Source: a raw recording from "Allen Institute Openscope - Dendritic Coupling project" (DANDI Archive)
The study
The authors image awake, head-fixed mice, free to run on a wheel, at two depths of visual cortex at once, to test whether coupling between apical dendrites and cell bodies depends on how well visual input matches predictions. Mice were habituated to regular stimuli, whose patterns were violated in later sessions.

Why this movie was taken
It is one excerpt of many recordings, not chosen for its content, and may be uneventful. Female mouse 641331 (Rbp4-Cre;Camk2a-tTA;Ai93, 166 days), lateromedial visual area; layer 5 pyramidal neurons express GCaMP6f (brighter when calcium rises). Left: nominal depth 60 µm, aimed at apical dendrites. Right: 315 µm, aimed at cell bodies. Bright cells can ghost at the same spot in the other panel. Clip 0 to 39.56 s, 135 frames; 6.8 Hz raw, two frames averaged, smoothed (more on the right), 3-frame running mean, so brief events are blurred. Motion-corrected by the authors; fixed contrast, set separately per panel; scale unknown. Movies, with 1 s blanks between: 'flower' forward then reversed 0.7-9.7 s; 'flower' reversed then forward 10.7-19.7 s; 'Touch of Evil' reversed 20.7-29.7 s; 'flower' forward 30.7-39.6 s. Running: near 0 until about 10 s, then about 3-16 cm/s, peaking near 31 at about 36-38 s.

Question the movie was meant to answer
How does activity in each plane vary over time, and does it relate between planes, to the movies or to running?

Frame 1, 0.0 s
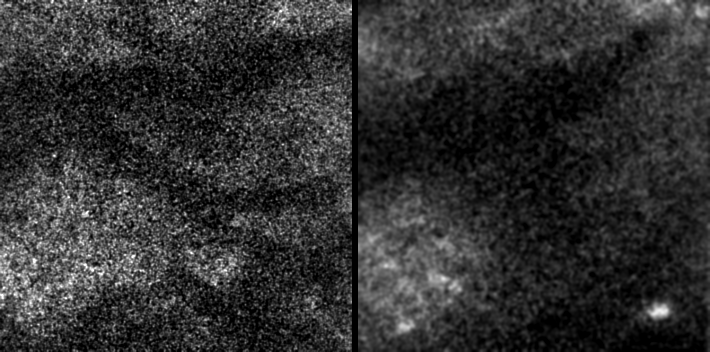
Layer 5 pyramidal neurons span the cortical depth: their cell bodies and basal dendrites collect mostly local and feedforward input, while each apical trunk climbs to a tuft near the surface, where feedback from other areas arrives. In other work, tuft calcium spikes can drive bursts at the soma, and backpropagating spikes can carry somatic activity up into the dendrite. The experiment asks whether this coupling changes when visual input departs from what the mouse has learned to expect. GCaMP6f reports calcium entering through voltage-gated channels and NMDA receptors, so somatic signal mainly follows spiking, while tuft signal mixes local and backpropagated events.

The mouse is now still and the first movie has not begun, so this frame samples resting activity. The dendritic plane shows only diffuse, patchy fluorescence, probably many fine unresolved tuft branches. In the somatic plane, one compact, isolated structure is bright, and a smaller group of bright spots sits within hazy neuropil on the opposite side; faint rings nearby may be cell bodies whose nuclei exclude the indicator. The dark bands crossing both planes are probably shadows of surface blood vessels. One frame cannot separate active cells from those that simply express more indicator.

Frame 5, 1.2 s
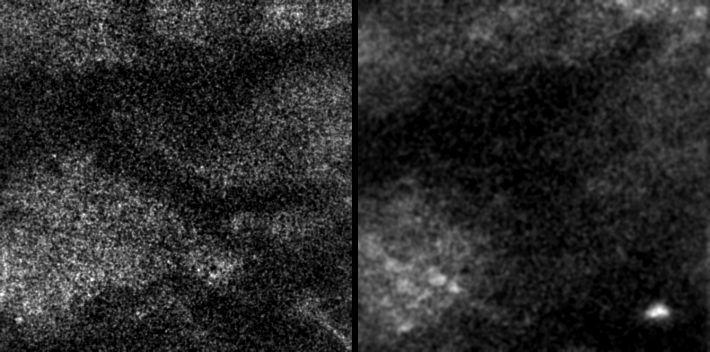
A short stretch of dendrite in the superficial plane may take up a little calcium: a thin oblique process near one corner, barely distinguishable at first, is clearer by 0.9-1.2 s. Its continuous, linear shape suggests one branch, which could fill through a local dendritic spike or spikes backpropagating from its soma. The rise is small, however, only about twice the trace's ordinary fluctuation, so an event here is tentative. The isolated bright structure in the somatic plane lies close to one end of this line, but it is compact and was bright throughout, so a simple ghost explains the line poorly. Nor does proximity show that they belong to one neuron.

The flower movie starts at 0.7 s, but the running mean blurs the onset too much to say whether vision triggered the change. The mouse is still, so running did not. The isolated structure is already bright enough to clip the display, and no population-wide response follows movie onset: the diffuse signal in both planes falls slightly instead.

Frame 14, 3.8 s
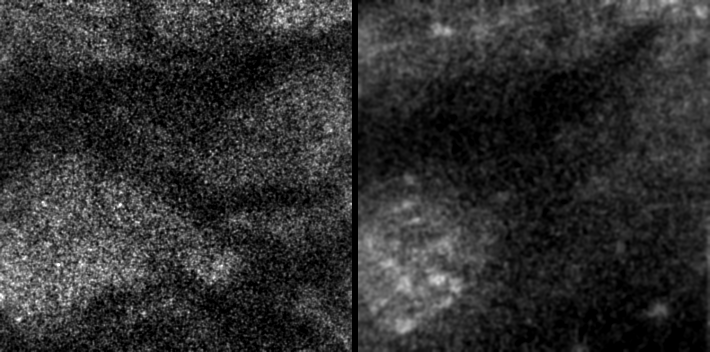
The isolated neuronal structure in the deeper plane is clearing calcium. Its signal falls steadily from 1.2 s to a faint remnant by 3.8 s, so the brightness noted earlier was largely activity, not just high indicator expression. A slow fall like this probably combines calcium extrusion and GCaMP6f unbinding with firing that tapers off. The nearby superficial branch also dims, most clearly by 1.8-2.1 s. The shared decline is compatible with coupling, but the branch emerged when the deep structure was already bright, so the link remains unproven.

Other deep elements become active at different times. A thin process above the bright cluster appears by 1.8 s and later shrinks to a short bright segment, while a separate compact spot near the opposite edge switches on by 3.5 s. The thin process is probably a dendrite, and some compact spots may be trunks cut across rather than cell bodies. With the flower movie playing and the mouse still, this staggered, sparse activity could be selective visual responses or spontaneous firing. The diffuse tuft signal shows no matching rise.

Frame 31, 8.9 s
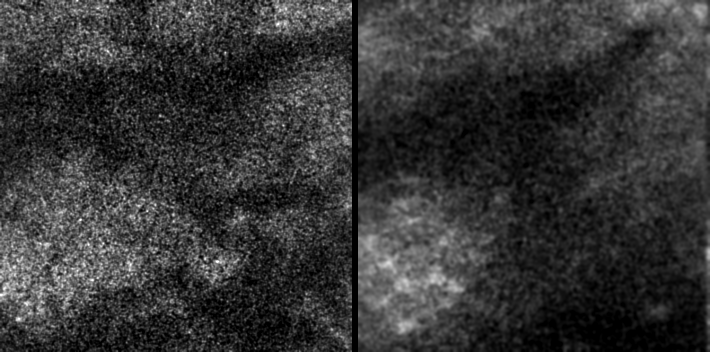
A set of thin dendritic branches in the superficial plane takes up calcium in a brief, shared event. A short segment is faintly visible at 7.1 s; several connected-looking stretches peak together around 7.7 s, are still bright at 8.0 s and are gone by 8.9 s. Such extended, near-synchronous filling suggests a regenerative tuft spike or backpropagating spikes reaching one neuron's tuft, rather than input confined to single spines. Whether all the segments belong to one cell is unclear. Both planes also brighten by roughly a tenth at about 7-8 s, but the superficial vessel shadows brighten almost as much as the tissue, so most of that superficial step is background rather than a wave of tuft calcium.

In the deep plane, the isolated structure becomes active again, peaking around 5.3 s before fading. The compact spot near the opposite edge flares around 6.5 s and is lost by 8.0 s. A different compact spot, across the vessel shadow from the cluster, brightens at 7.4-7.7 s, in step with the tuft event. It lies far to the side of the active branches, so it is no ghost, and one coincidence cannot make it their soma. The mouse is still, so running explains none of this, while single occurrences cannot link it to the flower movie.

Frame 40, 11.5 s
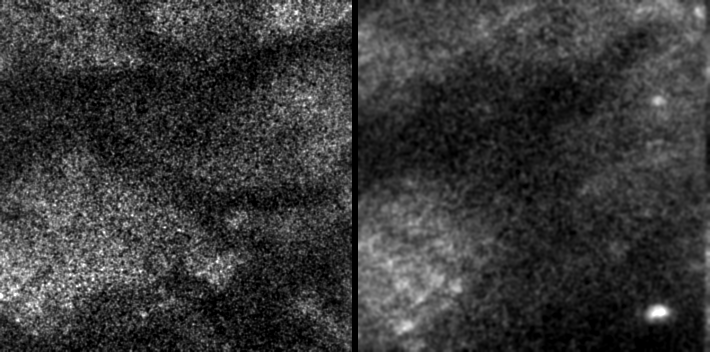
The isolated deep neuronal structure begins a new, strong bout of calcium entry, probably a burst or sustained firing. It stays near its resting remnant through 10.0 s, is clearly bright by 10.6 s, and remains high from 11.2 to 11.5 s. The rise falls close to both running onset (about 10 s) and the reversed flower movie (10.7 s), so arousal, vision and spontaneous firing cannot be separated. A faint patch rises directly above it in the superficial plane, as its ghost would, but the oblique branch beyond shows no comparable surge, which weakens the earlier suggestion that the two are coupled.

Other elements follow their own schedules. A short, thin tuft segment fills by 9.7 s, as the first movie ends, is strongest at 10.0-10.3 s in the blank, and empties by 11.2 s. A faint deep spot just outside the cluster brightens in step with it. The compact deep spot across the vessel shadow, seen at 7.7 s, is active again around 9.4-9.7 s, fades, then returns at 11.5 s; both spots are laterally offset from the tuft segment, so ghosts are unlikely. Diffuse tuft signal changes little over these two seconds, showing no broad recruitment by early running.

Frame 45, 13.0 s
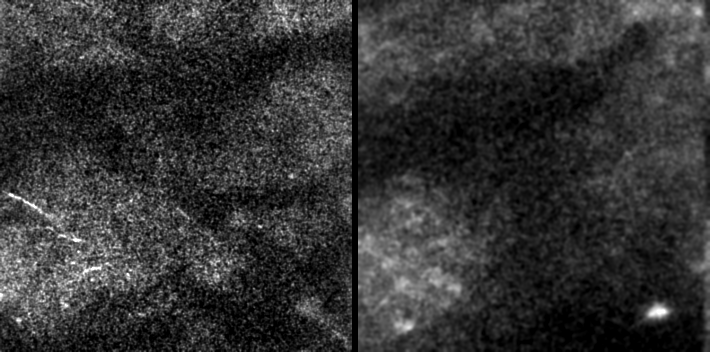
Calcium now enters several thin tuft branches almost together. Segments that are faint at 12.7 s are sharply bright by 13.0 s: one long, gently curved branch, a shorter piece beyond its end, and probably a fainter sliver farther off. Because the running mean spreads signal into neighbouring frames, the true onset may be faster and later than the faint first trace suggests. Filling along whole branches again fits a dendritic spike or backpropagating spikes, although a shared parent neuron is only a guess.

The isolated deep structure stays bright throughout, so its firing neither starts nor changes with this event. The compact spot near the opposite edge fades by 12.7 s, and the deep cluster beneath the active branches shows no flare. At nominally 315 µm, the plane is shallow for layer 5; related recordings in this mouse line aimed at somata at 375 µm even in slightly compressed cortex (PMC10192216), so the parent soma may well lie deeper. Running and the flower movie were already under way, and diffuse tuft signal does not rise with the event, so it is not part of a population-wide response.

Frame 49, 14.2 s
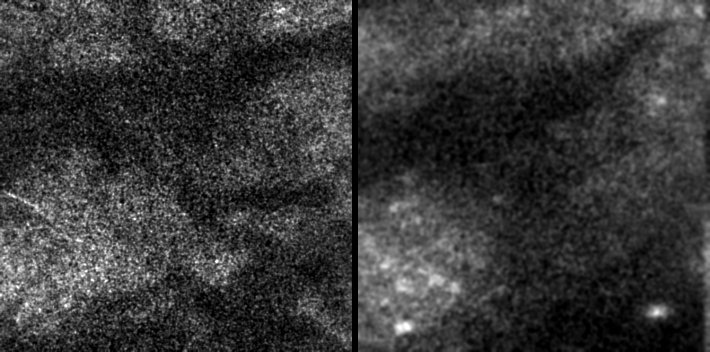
The tuft event peaks at about 13.3-13.6 s and then clears, with all its branches rising and falling nearly together. What I called one long branch now looks like two that converge in a narrow fork, probably a branch point, which makes a shared parent neuron likelier for those two. The shorter piece beyond, and a thin, bent process farther off, follow the same time course, but their connection is unseen. By 14.2 s only a faint trace of the fork remains. This quick loss fits a brief spike or burst followed by calcium extrusion, although slight axial motion while running could exaggerate it.

The deep plane behaves differently. The isolated structure dims gradually from 13.3 s, while one spot in the cluster brightens by 13.9-14.2 s and a faint compact spot appears near the opposite edge at 14.2 s. These late changes follow the tuft peak rather than share it, so none is an obvious somatic partner. Running and the flower movie continue, again without broad tuft recruitment.

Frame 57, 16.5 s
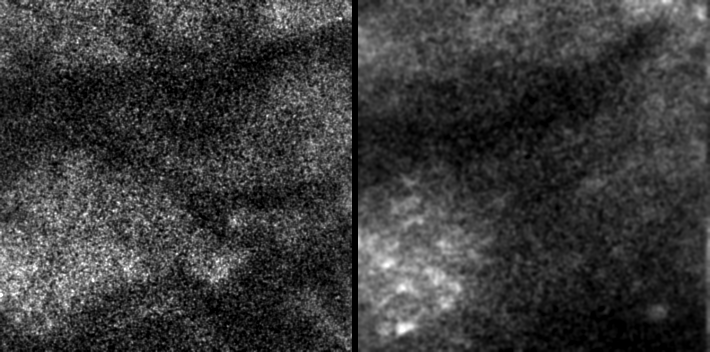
Several elements of the deep cluster take up calcium together while the tufts stay quiet. A compact element on the cluster's outer side, nearest the field border, and a spot beside the lower-border element both climb from about 14.8 s and peak at 15.6-15.9 s. The border element itself, already active at 14.5 s, flares again at the same moment. Near-simultaneous peaks suggest shared drive, or several neurites of one cell, more than a sequence of independent bursts; the border element's extra earlier peak shows that they are not locked together. As they decline, a smaller spot on the cluster's inner side appears by 16.2 s. A thin process and ring-like outlines also become clearer by 16.2-16.5 s. The rings could be cell bodies with dark nuclei, but a slight change in focal depth during running could reveal the same structures without any firing.

The isolated structure keeps clearing calcium and is close to its faint remnant by 16.5 s, ending a bout of about six seconds. The compact spot near the opposite edge peaks at about 14.5-14.8 s and is almost lost by 16.2 s. The forked tuft branches are silent after 14.5 s, so none of the later deep activity has a visible tuft counterpart. Running and the flower movie continue throughout, and this joint flare occurs once here, so neither can be named as its cause.

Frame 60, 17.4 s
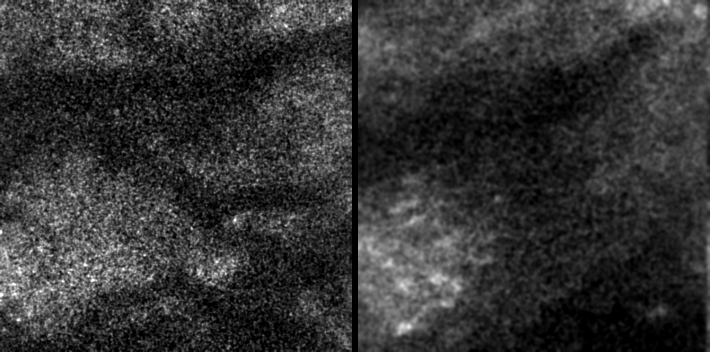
The deep cluster is settling after its joint flare. The bright spots still visible at 16.5 s fade over the next second, as expected if firing stops and calcium is pumped out, and the lower-border spot falls back to its usual modest level by 17.4 s. The ring-like outlines also blur, and a neighbouring thin process changes shape slightly. That combination favours a small focal shift during running as part of the explanation, because firing alone should not redraw several outlines together. The isolated structure sinks further into its faint remnant, with no new bout.

In the superficial plane, a short, thin tuft segment stands out a little more by 17.1-17.4 s. This may be weak calcium entry into one branch, but the change is small and movement could also sharpen it. No deep element rises with it. Diffuse signal in both planes dips slightly rather than rising, so continued running and the flower movie produce no broad recruitment over this second.

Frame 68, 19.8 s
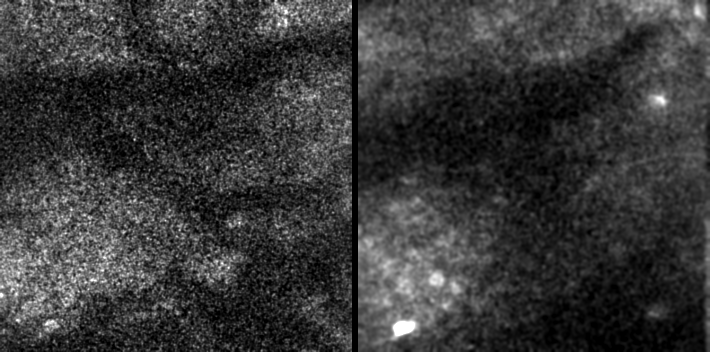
Two deep neuronal elements begin sustained calcium entry while most of their neighbours stay near baseline. The spot at the cluster's lower border rises by 18.3 s, is intense by 18.6 s and stays bright, suggesting continued firing rather than one brief burst. Inside the cluster, a round element appears as a ring by 18.6 s and brightens through 19.5-19.8 s. Its dim centre fits a cell body with an indicator-free nucleus. A focal shift probably helps reveal this outline, since nearby processes also redraw, but cannot easily explain the much larger border flare. The isolated structure brightens weakly around 18.3-18.9 s, then fades, and the compact spot across the vessel shadow switches on again by 19.5 s.

In the superficial plane, a small spot emerges by 19.8 s almost directly above the border element, so it is probably its ghost rather than a tuft response. The short tuft segment that filled around 10 s begins to brighten again at 19.8 s, just as the flower movie ends; other tuft branches show no clear event. The border and ring elements rise before that offset at 19.7 s, so it did not trigger them.

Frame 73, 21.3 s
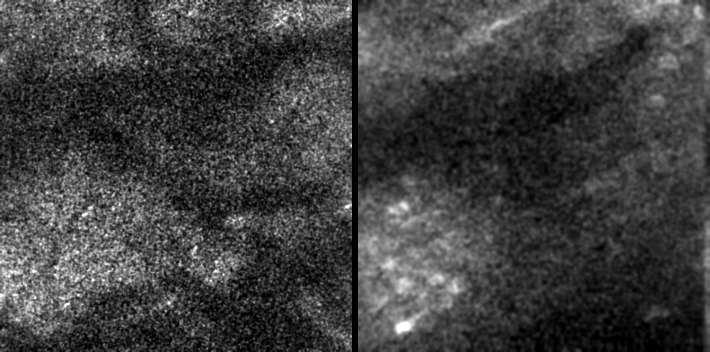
The neurons that were firing as the flower movie ended are now clearing calcium. The spot at the cluster's lower border shrinks steadily from 20.1 s but is still bright at 21.3 s, the ring-like cell body fades into its neighbours, and the compact spot across the vessel shadow, at its peak at 20.1 s, has lost most of its signal by 21.3 s. The superficial spot above the border element fades as that element dims, which supports calling it a ghost.

In the superficial plane, the short tuft segment that filled around 10 s fills again, peaking at 20.1-20.4 s. Both events fall in the blank after a flower movie, a repeat that could reflect the screen change, but two events cannot exclude chance.

Meanwhile a long, oblique process lights up across the deep plane, well away from the cluster. It is faint at 20.4 s and distinct by 21.0-21.3 s, as expected of a dendrite filling along its length. However, a faint rounded outline near the opposite edge also emerges, so a focal shift during running may contribute. A pair of spots in the upper cluster brightens late, by 21.3 s.

"Touch of Evil" begins at 20.7 s. The long process seems to start slightly earlier, but averaging blurs that order.

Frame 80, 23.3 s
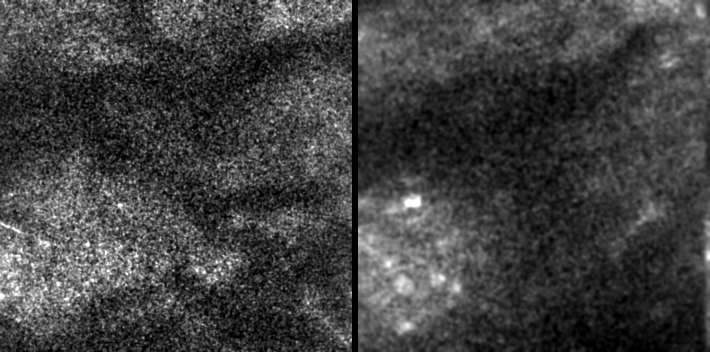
Several deep elements fire almost together, then clear calcium. The upper cluster pair peaks at 21.8 s. The rounded outline that emerged by 21.3 s brightens sharply, stays intense at 21.8-22.4 s, and fades through a ring-like stage by 23.3 s; its dim centre fits a cell body with an indicator-free nucleus. A smaller spot nearer the cluster peaks with it at 22.1 s, so these elements may share input, or some may belong to one neuron. I raised a focal shift for that outline, but so strong a flare means real calcium entry, perhaps already starting then.

Activity then moves on, in both planes. From 22.7 s a thin tuft branch, a branched deep process that is probably a dendrite, and a spot in the upper cluster rise within one frame of each other and peak at 23.0-23.3 s. This is a close match between planes, and their different lateral positions rule out a ghost. They could be parts of one neuron or separate cells sharing input, but a single match among many elements is weak evidence.

Both planes also reach their highest diffuse brightness of the clip so far as "Touch of Evil" plays and running is steady. Vessel shadows brighten too, so part is background, but tissue gains more than shadow. Weak broad activation is therefore possible, and neither the movie nor running can be singled out.

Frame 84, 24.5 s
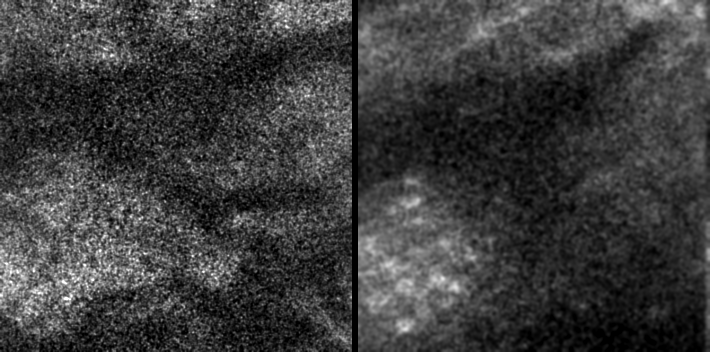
The elements that had just fired now clear calcium in both planes. The deep spot beside the cluster stays intense to 23.6 s, drops sharply by 23.9 s and leaves an elongated remnant by 24.5 s. That speed fits a short burst followed by calcium removal and GCaMP6f unbinding. The branched process near the opposite edge fades over the same period, and the tuft branch that filled by 22.7 s weakens from 23.6 s and is gone by 24.5 s. The branch, process and spot therefore overlapped closely on both the rise and the fall, but one shared event cannot make them one neuron.

Several outlines within the cluster redraw as the round, cell-body-sized element loses definition, and oblique streaks emerge in the deep plane on the far side of the vessel shadow from 23.9 s. These streaks may be dendrites filling, but so many simultaneous small changes suggest that a focal shift during running contributes, and it may also exaggerate the fading. The diffuse brightness of both planes peaks around 23.6 s and then eases while "Touch of Evil" continues, so the broad signal is not simply held up by the movie.

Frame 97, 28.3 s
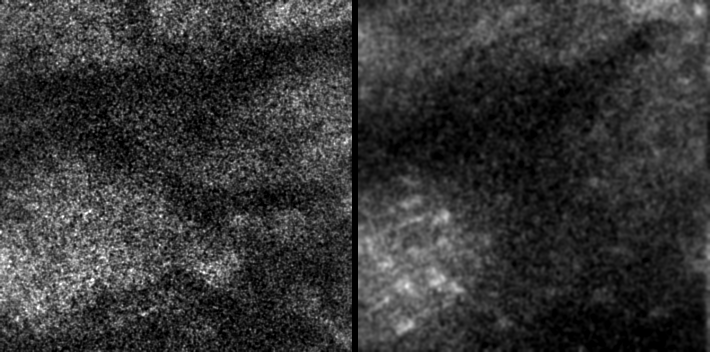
The superficial plane shows no clear tuft event now. The oblique branch near its corner, probably the one seen at 1.2 s, is faintly visible through most of these seconds, but it changes no more than it fluctuates elsewhere in the clip. Steady indicator fluorescence explains it at least as well as calcium entry.

In the deep plane, a short oblique process, probably a dendrite, stands out at 25.1 s and is nearly lost by 25.7 s. The cluster's upper pair dims, its lower-border spot remains visible near its usual level, and an inner-side spot strengthens around 25.7-26.0 s. By 28.0-28.3 s a spot flares at the cluster's upper inner flank with a thin process leading to it, perhaps a dendrite filling. Other outlines sharpen too, so a focal shift during running may contribute.

The diffuse brightness of both planes holds through most of "Touch of Evil" but falls around 28 s, as the mouse slows from about 13 to 3 cm/s. Vessel shadows dim as well, so slowing cannot be called the cause of a neural change.

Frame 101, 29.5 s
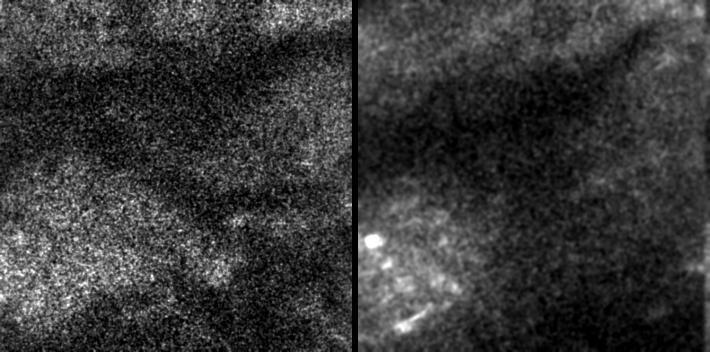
A deep neuron on the cluster's outer side, near the field border, starts a strong bout of calcium entry, probably a burst. It is barely distinguishable at 28.9 s, clear by 29.2 s and the brightest element in the plane at 29.5 s, too large a change for a focal shift alone. A smaller spot beside it also brightens, while a process running from the lower-border spot lights up along its length from 29.2 s. That looks like a dendrite filling, possibly from the border element, though continuity does not prove it.

Elsewhere in the cluster, the spot that flared at its upper inner flank and its thin process fade, and a round element briefly looks ring-like, so some refocusing during running probably continues.

In the superficial plane, a small spot appears directly above the flaring neuron by 29.5 s and is probably its ghost rather than a tuft response. A separate short tuft segment also emerges by 29.2-29.5 s. It lies far from the deep flare, so it is not that cell's ghost, and overlap in time alone does not make them partners. The deep rise begins before "Touch of Evil" ends at 29.7 s, so its offset is an unlikely trigger.

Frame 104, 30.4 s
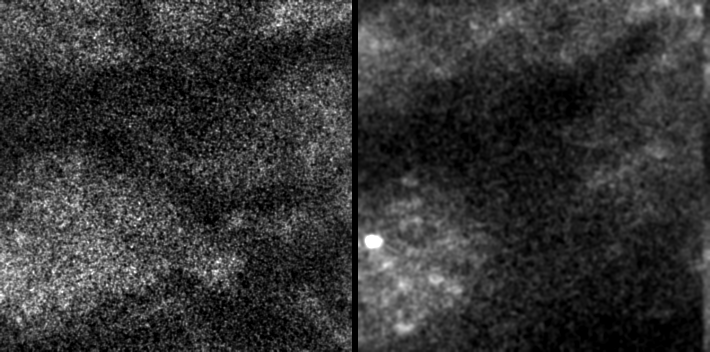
The strongly active neuron on the cluster's outer side stays intense through 30.4 s, well into the blank that followed "Touch of Evil" at 29.7 s. Its centre clips the display, but the clipped area is largest at 29.8 s and already shrinking by 30.1-30.4 s, so its calcium is probably beginning to clear. The movie's end did not quickly silence this cell, though averaging leaves it open whether firing weakened just before or just after.

Its neighbours part ways with it. The smaller spot beside it holds until 30.1 s and then drops, while the process running from the lower-border spot fades along its whole length from 30.1 s and is lost by 30.4 s, as that spot itself dims. This shared decline supports a dendrite belonging to the border element, although a ring-like outline appearing in the upper cluster suggests that refocusing during running contributes. The cell body that flared at 22 s brightens again weakly around 29.5-30.1 s.

In the superficial plane, the ghost above the bright neuron persists, while the short separate tuft segment is largely gone by 29.8 s, which gives no support for pairing that segment with the neuron. Diffuse tuft signal changes little.

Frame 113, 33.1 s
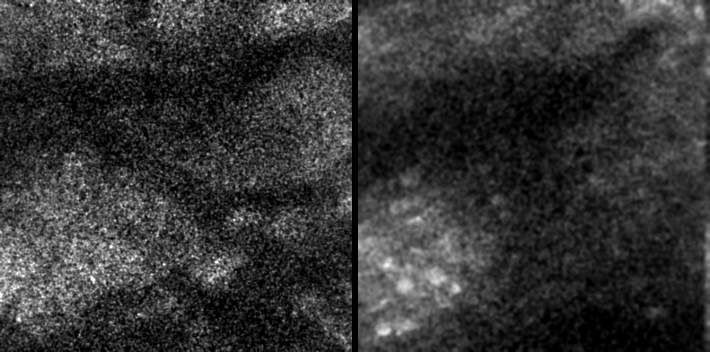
The neuron on the cluster's outer side ends its bout and clears its calcium. Its core is still clipped at 30.7 s but over a steadily smaller area, has shrunk much further by 31.3 s and leaves only a diffuse patch by 31.9 s. This decline was already under way before the flower movie started at 30.7 s, so the new movie did not begin it.

Other deep elements then take over. A thin process in the upper cluster, faint at 31.3 s, is sharpest at 32.5 s and shorter by 33.1 s, as expected of a dendrite briefly filling. A spot near the opposite edge is visible at 31.9-32.2 s and lost by 33.1 s, while a compact spot beside the lower-border element, the one that joined the flare near 15.9 s, fires again at 33.1 s. Several interior cluster spots also stand out more from 31.9 s; that shared, modest change could be weak firing or refocusing during running.

The tufts show no clear matching event, so this strong deep bout ends without a superficial counterpart beyond its own ghost.

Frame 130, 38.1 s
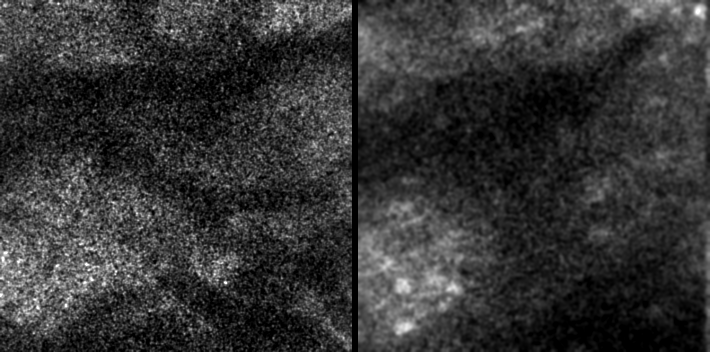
A long, thin tuft branch takes up calcium in a brief event close to peak running. It is absent at 36.3 s, filled along a gentle curve at 36.9-37.2 s and gone by 38.1 s, with shorter bright pieces nearby. This again fits a dendritic spike or backpropagating spikes in one or a few cells. Diffuse tuft signal does not rise, so even fast running with the flower movie does not visibly recruit the population.

Some deep elements overlap this event. The lower-border element rises from 35.4 s and peaks at 36.9-37.2 s, with the branch, before dimming by 38.1 s. The compact spot across the vessel shadow from the cluster, faint at 35.4 s, is bright from 36.0 to 37.2 s and lost by 38.1 s. Both began rising about a second before the branch and have also fired without it, so neither is an obvious partner; rising arousal or speed could drive all three. A cluster spot also brightens at 37.2-37.5 s, but lies near the branch's projected position, so ghosting prevents calling it a somatic partner.

Earlier, the compact spot beside the border element reached its peak at 33.4-33.7 s and then cleared, before the mouse sped up. By 38.1 s a far-corner spot and two faint patches emerge, where refocusing during running may contribute.

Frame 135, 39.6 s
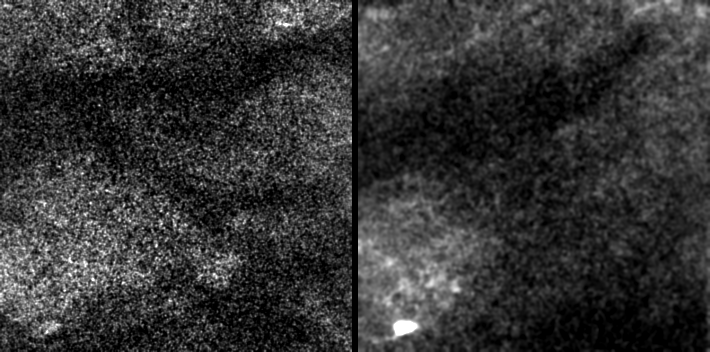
The element at the deep cluster's lower border enters another intense bout, at least as strong as its bout around 19-20 s, probably a burst or sustained firing. It is a modest spot through 38.1 s, saturates the display by 38.7 s and still does at 39.6 s, over an area that is growing, so no decline has begun when the clip ends. From about 39.3 s a thin process beside it stands out, perhaps its dendrite filling. A small superficial spot directly above appears with the flare and is almost certainly its ghost, as at 19.8 s.

Other deep elements go quiet: the two faint patches are nearly lost by 39.0 s, and an interior cluster spot dims. A short segment near the opposite edge of the tuft plane, close to the one that filled around 10 and 20.4 s, brightens late, without an obvious deep partner.

The flare follows peak running and comes late in the flower movie, but this element also fired at other times. Across the clip, mostly sparse bouts followed individual schedules, with a few joint flares, and no tuft-soma pair was established.

